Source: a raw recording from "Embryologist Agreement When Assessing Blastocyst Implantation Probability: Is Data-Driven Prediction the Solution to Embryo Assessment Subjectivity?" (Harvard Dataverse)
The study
The collection holds 143 recordings, each of one human embryo in a time-lapse incubator. Embryologists and a computer model graded the videos for implantation probability, to examine how far assessors agree; three embryologists also gave morphology scores. There are no treatment or control groups.

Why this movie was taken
It is one recording of many, not chosen for what it shows. One living embryo lies in a round culture microwell (EmbryoScope-type incubator, inferred); the large ring is the well wall. Grey is label-free transmitted light at one focal plane, with no fluorescent marker. 460 frames, about 15 min apart (slightly uneven), run from 0.7 h to 115.6 h on the instrument's clock; frame 100 = 25.5 h, 200 = 50.5 h, 300 = 75.5 h, 400 = 100.6 h. Clock zero is not stated (inferred: insemination). Pixel size, insemination method, culture conditions, and this embryo's grade and outcome are not given. No stimulus or treatment is recorded. The video is compressed, shrunk to 360 px and not registered, with corner labels blanked. Abrupt whole-field changes in position, focus or brightness are probably from the instrument or dish handling.

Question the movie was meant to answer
What visible changes does this embryo undergo during culture, and when, that an assessor could use to grade it?

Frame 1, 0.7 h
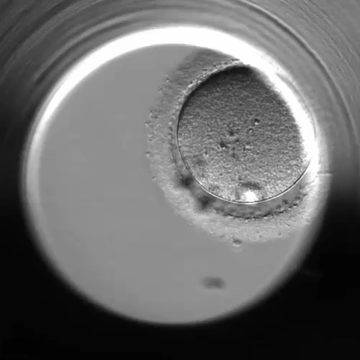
This is a single human egg, apparently just inseminated, still one large cell inside its zona pellucida, the glycoprotein coat that will hold the cleaving cells together. The egg supplies nearly all the cytoplasm, mitochondria, maternal mRNA and protein that early development uses; in human embryos, major transcription from the embryo's own genome begins only around the four- to eight-cell stage. Sperm entry normally triggers calcium oscillations that release the egg from metaphase II arrest, leading to second polar body extrusion, two pronuclei, and then cleavage divisions that partition the cytoplasm without growth. Compaction and a fluid-filled blastocyst should follow by about day five. The recording tests whether, when and how evenly this embryo passes those steps, which is what graders score.

At present the cytoplasm is undivided and finely granular, with a few small inclusions near the centre and no pronuclei, as expected if clock zero is insemination. The thick zona surrounds the cell with a speckled inner border, separated from the membrane by a narrow perivitelline space. No polar body can be identified with confidence, and the bright spot at the cell margin could be a refractile inclusion or an optical effect. The absence of cumulus cells this early suggests ICSI, but fertilization itself is not yet visible.

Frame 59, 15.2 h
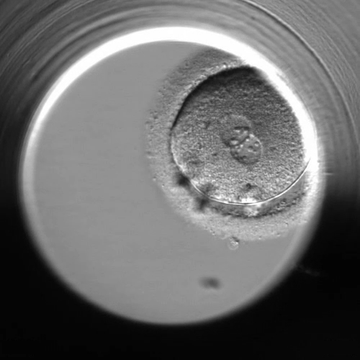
The egg has been fertilized and is now a zygote with two pronuclei, most likely one maternal and one paternal. Meiosis resumes first: the bright spot at the cell margin stays inside the membrane until about 2 h, then a refractile body rises from it into the perivitelline space between 2.2 and 2.7 h and lengthens through 4.5 h. This is probably the second polar body, which on average leaves the egg 3.0 h after ICSI [PMC10794723], although its neck is not resolved.

Both pronuclei become visible between about 6.7 and 7.2 h, as nuclear envelopes form around the two decondensing chromosome sets, a timing that fits clock zero at insemination. They lie side by side as soon as they are clear, so any migration together was brief or hidden; in human zygotes, microtubules and dynein draw pronuclei together.

Both then enlarge, probably by importing nuclear proteins while DNA replication proceeds. Their nucleolar precursor bodies start small and scattered; by 15.2 h several larger ones lie along the shared interface, more clearly in one pronucleus, suggesting fusion and clustering. Chromatin associated with them also gathers there in human zygotes, which may help the parental genomes unite on the spindle. Both pronuclei persist, so mitosis has not begun.

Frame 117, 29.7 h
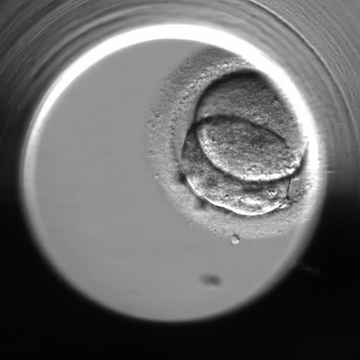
The zygote has completed its first mitosis and is now a two-cell embryo. Its pronuclei are still present at 20.5 h, with nucleolar precursors near their interface, but are gone at 20.7 h. Cdk1-driven envelope breakdown has probably released both parental chromosome sets for spindle capture. About 2.3 h later, at 23.0 h, the cell margin indents, and by 23.2 h an actomyosin ring, inferred from the finished cleavage, has split the cell.

The daughters lie roughly along the former interface as soon as they appear, as expected if the spindle formed there. They look similar in size. Clear blebs or small fragments surface beside the lower daughter from 23.5 to 24.5 h, one of them perhaps the polar body already in that space, and fine strands span the perivitelline space by 24.7 h.

The daughters overlap as they form, roll apart to a narrow contact at 24.7 h, then overlap again from 25.2 h; the central lens is best read as that overlap, not a third cell. The blastomeres have probably tilted or settled together inside the zona. No nuclei are resolved, but the unchanged cell number to 29.7 h fits interphase and DNA replication.

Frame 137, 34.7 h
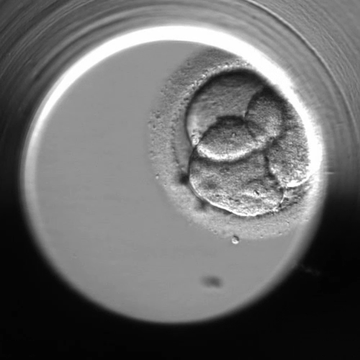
One of the two blastomeres has divided, giving most likely a three-cell embryo. Both cells keep their shapes and broad overlap from 29.7 to 34.2 h. A partial cleft crosses the blastomere farther from the small particle on the zona at 34.5 h, and by 34.7 h that cell has become two, one of them against the well wall, while its sister still looks undivided. The small rounded area is best read as overlap between the new daughters, and the central lens as overlap with the older sister, although a hidden fourth cell cannot be excluded.

The two-cell stage lasted about 11 h, enough for a full cycle of DNA replication and preparation for mitosis, probably still run by maternal proteins and mRNA. The contractile ring itself is not resolved. The sisters are slightly out of step, perhaps through small differences in Cdk1 activation. A short three-cell stage is common in human embryos, so graders time how soon the other cell follows. Fragmentation remains slight.

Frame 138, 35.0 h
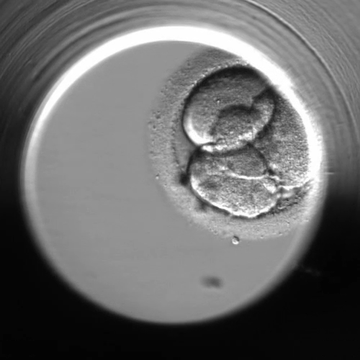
The older sister blastomere now seems to be dividing as well, which would take the embryo from three cells to four within about half an hour of the first second-round cleft. In the 15 minutes since 34.7 h, two curved contours have appeared inside this previously undivided cell, an upper arc and a bright lower edge, as expected if one new daughter lies partly over the other. The notched inner contour under the upper cell fits the far margin of the same overlying daughter. Its outer outline shows no deep furrow, which is understandable if the cleavage plane lies nearly in the image plane. Such near-synchrony fits sister cells that inherited similar maternal cell-cycle regulators.

The alternative is that the wall-side daughter of the first division has spread across an undivided sister. That cannot be ruled out from one view, so four cells are probable rather than proven.

The first pair is meanwhile relaxing: the upper daughter is rounder, with a nearly complete outline, probably because cortical actomyosin tension falls after mitosis and the daughters settle against their neighbours within the zona. The small bright bodies at the lower junction may be cytokinetic blebs or fragments.

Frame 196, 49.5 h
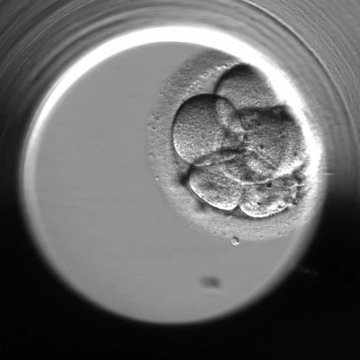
The embryo paused at four cells for a full cell cycle and has now begun its third round of cleavage. The bright edge that appeared in the older sister at 35.0 h can be followed without a break to 36.2 h, when it is the lower margin of a complete fourth cell. The three-cell stage therefore lasted only about half an hour. Three blastomeres meet around a small central gap, while the fourth lies above or below them as a round outline. This roughly tetrahedral packing is common when successive spindles divide in different planes.

Four cells persist to 47.8 h, about 13 h, with little rearrangement, enough time for DNA replication. Granules clustered in the upper blastomere at 42.3 and 44.8 h sit inside a faint round outline by 45.3 to 46.5 h, so they probably mark its nucleus. Both are gone at 47.0 h, as expected when the nuclear envelope breaks down before mitosis.

The lower blastomere cleaves first, at 48.0 h, and the upper one follows at 48.7 h, leaving a large round daughter facing the open well. By 49.5 h at least six blastomeres seem likely, but the cells overlapping at the centre prevent an exact count. Embryonic transcription is probably rising now, though these images cannot show it.

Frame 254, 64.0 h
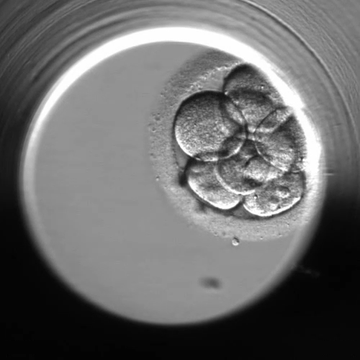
The embryo has finished its third cleavage round and now holds about eight blastomeres, still uncompacted. The cells overlapping at the centre at 49.5 h divide between 51.2 and 51.7 h, when smaller round outlines replace the broad central ones, so the round that began at 48.0 h took about 3.5 h. The two lower cells stay separate. The daughters shift for several hours as they settle against one another.

A cleft in the upper central outline deepens slowly from about 57 h and is wide by 61.5 h. Earlier cleavages finished within 15 to 30 minutes, so this is better read as two existing cells moving apart than as a late cytokinesis. The blastomere facing the open well looks larger than most others and has stayed round since it formed at about 49 h, so its shape does not mark mitosis; its outline simply becomes more complete as its neighbours shift.

Distinct, curved outlines show that cortical tension still outweighs adhesion; in human embryos, stronger contractility at the outer surface with E-cadherin contacts later drives compaction. Fragmentation remains slight.

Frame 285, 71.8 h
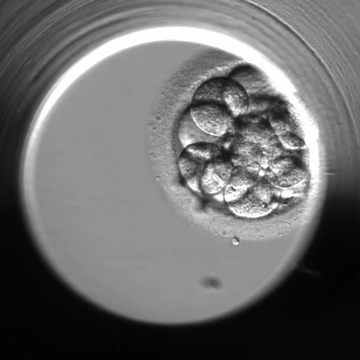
The embryo has gone through most of its fourth cleavage round, passing from about eight cells to probably 14 or more in roughly 3 h. Cell number changes little through 66.0 h. New small outlines appear first among the lower cells at 66.3 h. The large blastomere facing the open well is still one round cell at 66.5 h, but overlapping smaller cells take its place by 67.0 h, about 18 h after it formed. The central cells and the long blastomere below it follow between 68.3 and 69.3 h.

From 69.3 to 71.8 h the daughters mostly shift and settle. Central cells lose clear borders and seem drawn together, perhaps as E-cadherin contacts and outer cortical contractility begin compaction; stacked small cells would look similar. Peripheral cells remain round with deep clefts, so compaction is partial at most. A pale, round-edged profile is exposed between the two outer groups as granular cells move off the place where the large blastomere divided. It is best read as an out-of-focus daughter of that cell, though a large clear fragment is possible.

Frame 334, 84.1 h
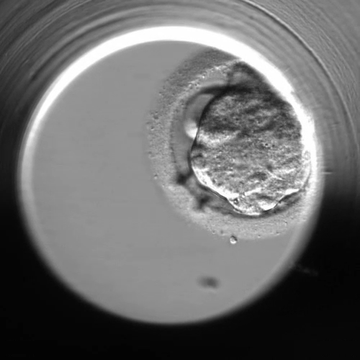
The embryo has compacted into a morula, and most of the change came late. Through 77.8 h the blastomeres stay round with deep clefts. Borders reappear among the central cells at 73.8 h, so the blurring at 71.8 h was probably stacked cells rather than early compaction. By 80.1 h lower and central cells flatten against one another. By 82.1 h they form one smooth-edged mass while the upper group is still lobed, and by 84.1 h that group has joined it.

Actomyosin tension at the outer cortex, coupled to E-cadherin contacts, probably pulls the cells together, as shown experimentally in human embryos. The mass draws away from the zona, widening the perivitelline space. Cell borders are hidden, not lost, and apical-basal polarity may be developing unseen.

The pale, round-edged profile beside the mass is about as large as its neighbours at 73.0 h and keeps its outline through this retraction, so it is most likely a cell excluded from compaction, or a large fragment. A smaller body near the well wall may also be excluded. No cavity is evident.

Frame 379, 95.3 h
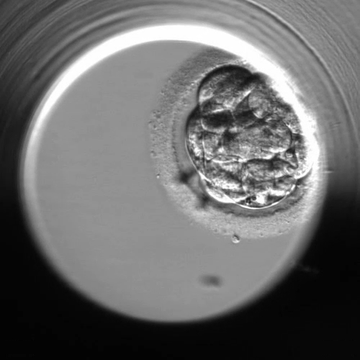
The morula does not stay smoothly compacted. Its surface cells repeatedly bulge and settle back, and it is now probably starting to take up fluid. At 85.6 h one cell rounds out on the side facing the open well and a broad bulge stands out from the lower margin; by 85.8 h that bulge shows two profiles, perhaps daughters of one division. The lower pair flattens again by about 87 h, while the open-well cell still protrudes. Such brief rounding could be mitosis or a local loss of cortical tension or adhesion.

The pale body is a rounded, clear structure with a circular inclusion, perhaps a nucleus or vacuole, from 88.6 to 90.1 h, supporting an excluded cell or fragment. It does not stay apart. From about 90.6 h a granular cell covers its upper part, and at 92.8 to 93.8 h its clear lower part remains as a shallow crescent pressed against the mass. By 95.3 h it has no separate outline, so it has probably flattened onto the surface or been taken in.

By 95.3 h curved borders and angular gaps reappear throughout the mass. Early blastocoel fluid, driven in other mammals by Na⁺/K⁺-ATPase behind sealing tight junctions, could open such spaces, but partial decompaction would look similar. No single cavity is established.

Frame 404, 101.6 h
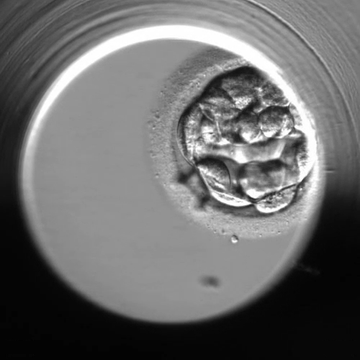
The embryo is cavitating and is now an early blastocyst, which supports fluid uptake over decompaction as the cause of the gaps at 95.3 h. Clear pockets open at 96.3 h beside a small round cell on the open-well side and between the lower cells. The lower spaces enlarge through 98.3 h, and from 99.6 h a clear band broadens across the embryo until, by 101.6 h, it separates the upper cell cluster from the lower cells. In mouse embryos, Na⁺/K⁺-ATPase draws in water and pressurized fluid parts cell contacts, so small lumens coarsen into one; a similar process is likely here, although some pockets could be vacuoles.

The outer cells facing the open well stretch into a thin crescent, as expected of trophectoderm. The rounded upper cells may include inner cell mass, but their fate is not established. The zona is not obviously thinner, so expansion has barely begun. A granular body bulges from the lower margin by 100.6 h and enlarges by 101.6 h, perhaps a cell left out of the epithelium.

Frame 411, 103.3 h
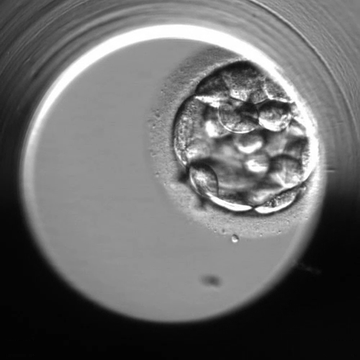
The early blastocyst is still taking up fluid, and its cavity is deepening while the outer cells are stretched into an epithelium. Between 101.6 and 103.3 h the clear band spreads down toward the lower wall, and the embryo's margin pushes outward toward the zona. The granular cell I suggested had been left out flattens into a thin crescent along the lower edge, so it is more likely trophectoderm. Luminal pressure probably stretches these cells, with tight junctions limiting leakage.

The broad lower cell mass is continuous at 102.3 h but has two lobes by 102.8 h, either through division or as overlapping cells part. One lobe then dwindles to a small rounded profile in the cavity by 103.3 h. A second bright profile emerges below the upper cluster from 102.3 h and looks separate by 103.3 h. These could be loosely attached cells, fragments, or the tips of cells above or below focus. The rounded upper cells remain possible inner cell mass.

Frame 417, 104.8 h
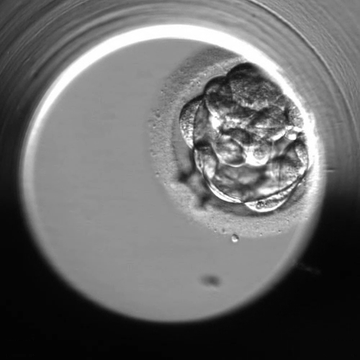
The early blastocyst has begun to lose cavity fluid and is partly collapsing, reversing the expansion seen up to 103.6 h. The first contraction is abrupt: by 103.8 h the upper outer cells round into lobes and pull away from the zona, the thin cell facing the open well thickens into a cap, and the embryo's profile is about a tenth smaller. Part of this is regained on the open-well and lower sides by 104.6 h, so inflow may briefly have outpaced the loss. By 104.8 h the margin has drawn in again, the perivitelline space has widened and the cavity is visibly smaller.

Fluid is probably escaping through leaky cell contacts, letting the stretched cortex recoil. In mouse blastocysts, high tension and mitotic rounding can open trophectoderm junctions, but no division is resolved here. Active contraction could also expel fluid; how human blastocysts collapse remains unclear [PMC10546075].

The inner cells crowd down into the shrinking space. The bright profiles I called possible fragments join and fill out into rounded cells touching the upper cluster by 104.6 h, so they were probably cell tips. If the junctions reseal, pumping could refill the cavity.

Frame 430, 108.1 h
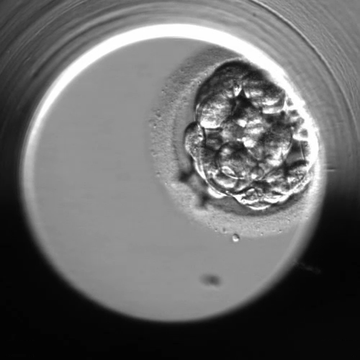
The blastocyst finishes collapsing and is starting to refill. By 105.3 h inner cells cover most of the former cavity, and by 105.8 h rounded cells fill it, about 2 h after the outer cells first pulled back. The embryo's profile is then roughly a quarter smaller than at 103.3 h and stays so until about 106.8 h, with the open-well, lower and upper margins all drawn in. So deep a loss of profile is more than cells shifting into focus; fluid has left the cavity.

With luminal pressure lost, cortical tension probably rounds the cells, which keep rearranging through 107.6 h. The thick cap facing the open well becomes a large granular cell by 106.3 h, and a smaller bulge sits below it from 107.1 h; division or a neighbour rounding up could explain this.

The upper margin has moved back toward the zona by 107.1 h and the open-well margin follows, halving the deficit in profile by 108.1 h. Clear gaps then open beside the well wall and between the central cells and the open-well outer layer, consistent with resealed trophectoderm pumping fluid again. Loosened contacts could look the same, and no single cavity has returned. The inner cell mass cannot be identified.

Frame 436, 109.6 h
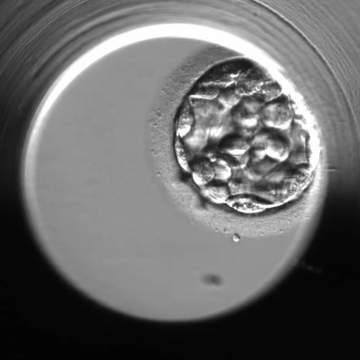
The blastocyst is refilling, which favours resealed trophectoderm over the loosened contacts I left open at 108.1 h. Sustained swelling implies that the junctions hold pressure again, probably while Na⁺/K⁺-ATPase drives ions and water follows, partly through aquaporins, as shown in mouse.

The outer layer responds first: by 108.8 h its lobed outline has smoothed and moved toward the zona on the open-well side, largely closing the perivitelline space there. The granular cell facing the open well and the bulge below it flatten into neighbouring crescents, so both are probably trophectoderm that had rounded during collapse. The upper cells also thin into plates by 109.1 h.

Between 108.8 and 109.6 h the clear space beside that layer widens and the lower space clears, while outward growth slows. Rounded cells still cross the centre; they may be inner cells or trophectoderm above or below focus. They form no compact cluster, so the inner cell mass remains unidentified. The zona is not clearly thinner.

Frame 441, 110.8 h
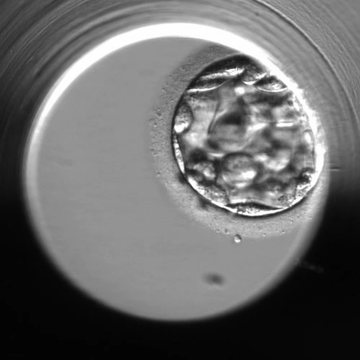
The blastocyst keeps refilling, and its outer cells are being stretched into a more continuous trophectoderm. By 110.8 h the lobes along the lower margin have flattened into a smooth, thin rim pressed against the zona, and the outline has moved slightly outward. This fits sustained luminal pressure and junctions that still hold.

The interior changes fastest: the rounded cells crossing the centre at 109.8 h give way by 110.1 h to broad, faint contours, while the peripheral cells stay fairly sharp. Small lumens have probably merged, pushing these cells toward the wall above or below focus or flattening them. The curved edge sharpening beside the open-well space by 110.8 h could be a stretched cell or a lumen boundary. A small focal shift could contribute, so one continuous cavity is not proven.

A large rounded cell becomes clearer in the lower centre from 110.3 h, as a ring-like profile beside it, perhaps a vacuole or small cell, fades. No compact inner cell mass is established, and zona thinning is at most slight.

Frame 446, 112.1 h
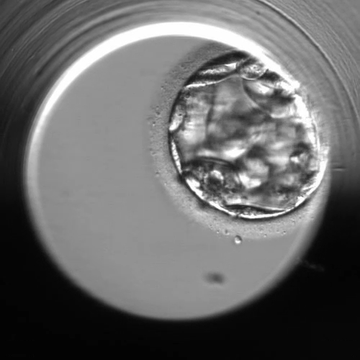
The blastocyst keeps expanding, so its trophectoderm is still holding pressure as the cavity refills. Its outline moves outward by about 4% in radius on both the open-well and lower sides, and the bulging cell on the open-well side flattens into a crescent against the zona by 112.1 h. The zona's outer edge moves much less below, so the coat there has thinned by roughly a tenth since 110.8 h, as expected if the growing embryo compresses and stretches it.

Inside, the large rounded cell in the lower centre loses its border from 111.3 h and is gone by 111.6 h. It has probably been flattened or shifted out of focus, since no division is resolved. From 111.8 h, a granular mass with a smooth, curved upper border and a ring-like profile, perhaps a vacuole or small cell, becomes clear along the lower open-well wall. It could be cells gathering as inner cell mass, or thick trophectoderm seen obliquely. A second curved boundary appears beneath the upper cells near the well wall, probably a lumen edge or a stretched cell. The blurred centre fits cells above or below a growing cavity, but one continuous lumen is still not proven.

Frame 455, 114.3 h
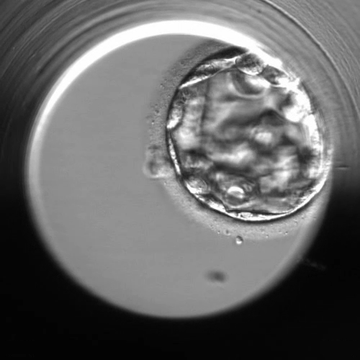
The expanding blastocyst first contracts slightly, then swells again as material appears to push through its zona, a possible first sign of hatching. Between 112.6 and 112.8 h its outline draws in abruptly by about 3% in radius on both the open-well and lower sides, and it regains that size only by about 113.8 h. A brief leak or contraction, much smaller than the collapse at 103.8 h, would explain this; the quick recovery shows that the epithelium soon holds pressure again.

Cells inside change shape with the contraction. The broad curved boundary near the well wall gives way to two rounded profiles between 112.3 and 112.8 h, and the lower granular mass loses its smooth border and breaks into smaller rounded profiles. Cells rounding as tension drops is the simplest reading, though division could contribute. This weakens my suggestion that inner cell mass was gathering there.

During the re-expansion a faint swelling appears in the zona on the open-well side at 113.8 h, and by 114.3 h a pale, rounded body projects past its outer edge. Luminal pressure could force trophectoderm or a cell fragment through a narrow opening. The zona is still thick here, so a pre-existing gap, such as an ICSI puncture, is plausible, but no opening is resolved and a loose fragment squeezing out would look similar.

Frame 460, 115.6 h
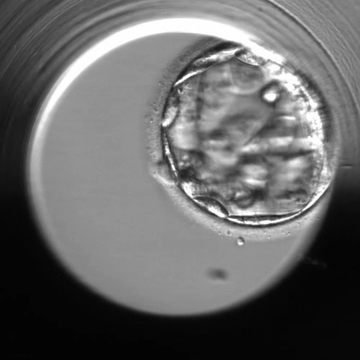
The blastocyst ends the recording still expanding, and its zona is thinning further. The embryo widens by about 5% while the outer edge of the zona barely moves, so the coat narrows by roughly a fifth on both the open-well and lower sides. Continued fluid pumping behind sealed junctions probably drives this, and the trophectoderm stretches into thin plates, with lens-shaped thickenings probably marking cell bodies.

The body outside the zona is largest at 114.6 h and shrinks from 114.8 h to a small tag by 115.6 h. Growing pressure should have enlarged a herniation, so hatching, as I suggested, now looks less likely; a retracting cell protrusion or a fragment leaving focus fits better.

Inside, crowded rounded profiles give way to broad contours and straight edges, mostly between 114.6 and 115.3 h, as expected of cells flattened around a larger cavity, though focus may contribute. The small refractile body with a dark rim, clear by 115.3 h, may be a fragment or vacuole. A compact inner cell mass is still not identifiable, leaving a key grading feature unresolved.

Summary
The embryo partitions egg cytoplasm by cleavage, then builds an epithelium that pumps and holds fluid. A probable second polar body emerged from 2.2 to 4.5 h; two pronuclei were visible by 7.2 h and gone at 20.7 h. Two cells were present at 23.2 h, three at 34.7 h and probably four by 35.0 h. A third cleavage round, from 48.0 to about 51.7 h, gave about eight cells, and a fourth, from 66.3 to about 69.3 h, probably 14 or more. Between 80.1 and 84.1 h the cells compacted, probably through cortical actomyosin tension and E-cadherin contacts, though surface cells later bulged again.

Fluid pockets opened from 96.3 h and made an early blastocyst by 101.6 h. It collapsed in steps between 103.8 and 105.8 h, losing about a quarter of its profile, as expected if junctions leaked, then refilled from about 107 h to its former size by 108.8 h, implying that they resealed. A second contraction of about 3% in radius at 112.8 h was made good within about an hour. By 115.6 h stretched trophectoderm lined a thinned zona. Ion pumping is inferred from other mammals; nothing molecular was imaged here.

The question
The movie answers this partly. It shows clear gradable steps: two pronuclei (7.2 to 20.5 h), two similar cells (23.2 h), a three-cell stage of about half an hour, a four-cell stage of about 13 h, slight fragmentation, compaction (84.1 h), cavitation (96.3 to 101.6 h), partial collapse (103.8 to 105.8 h) and expansion with zona thinning (110.8 to 115.6 h). Cell counts after four cells are estimates, because blastomeres overlap in one focal plane. Trophectoderm is visible at the rim, but no compact inner cell mass was identified, so a main part of blastocyst grading stays open. Pooled studies link collapse to lower euploid and pregnancy rates [PMC10546075], but with neither grade nor outcome given, this movie cannot show which changes predict implantation.

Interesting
First, during the collapse flattened outer cells rounded up, then flattened again as fluid returned, and a smaller contraction followed about nine hours after the first. This could mean that a junction gave way under tension or during an unseen division, or that the cells contracted. The shape change is clear; its cause is not. Faster imaging in several planes with membrane and chromatin dyes, plus a tracer for leakage, could separate these in donated embryos.

Second, the small body outside the zona (113.8 to 115.6 h) appeared as the embryo re-expanded from that contraction, not far from dark spots inside the zona visible from 0.7 h. An old weak point, perhaps an ICSI puncture, could have let a protrusion or fragment through, but confidence is low. Insemination records, focal stacks and zona staining would test it.

Third, a pale body beside the morula can be traced back to where one large blastomere divided at about 67 h. It stood apart from the compacted mass, then was partly covered and pressed against it by 93.8 h. It may be an excluded cell that was taken back in; confidence is moderate. In another study, excluded cells stayed outside the blastocyst and often carried chromosome losses from abnormal mitoses [PMC5575028]. Lineage tracking and single-cell chromosome analysis could show this cell's fate and whether it was aneuploid.

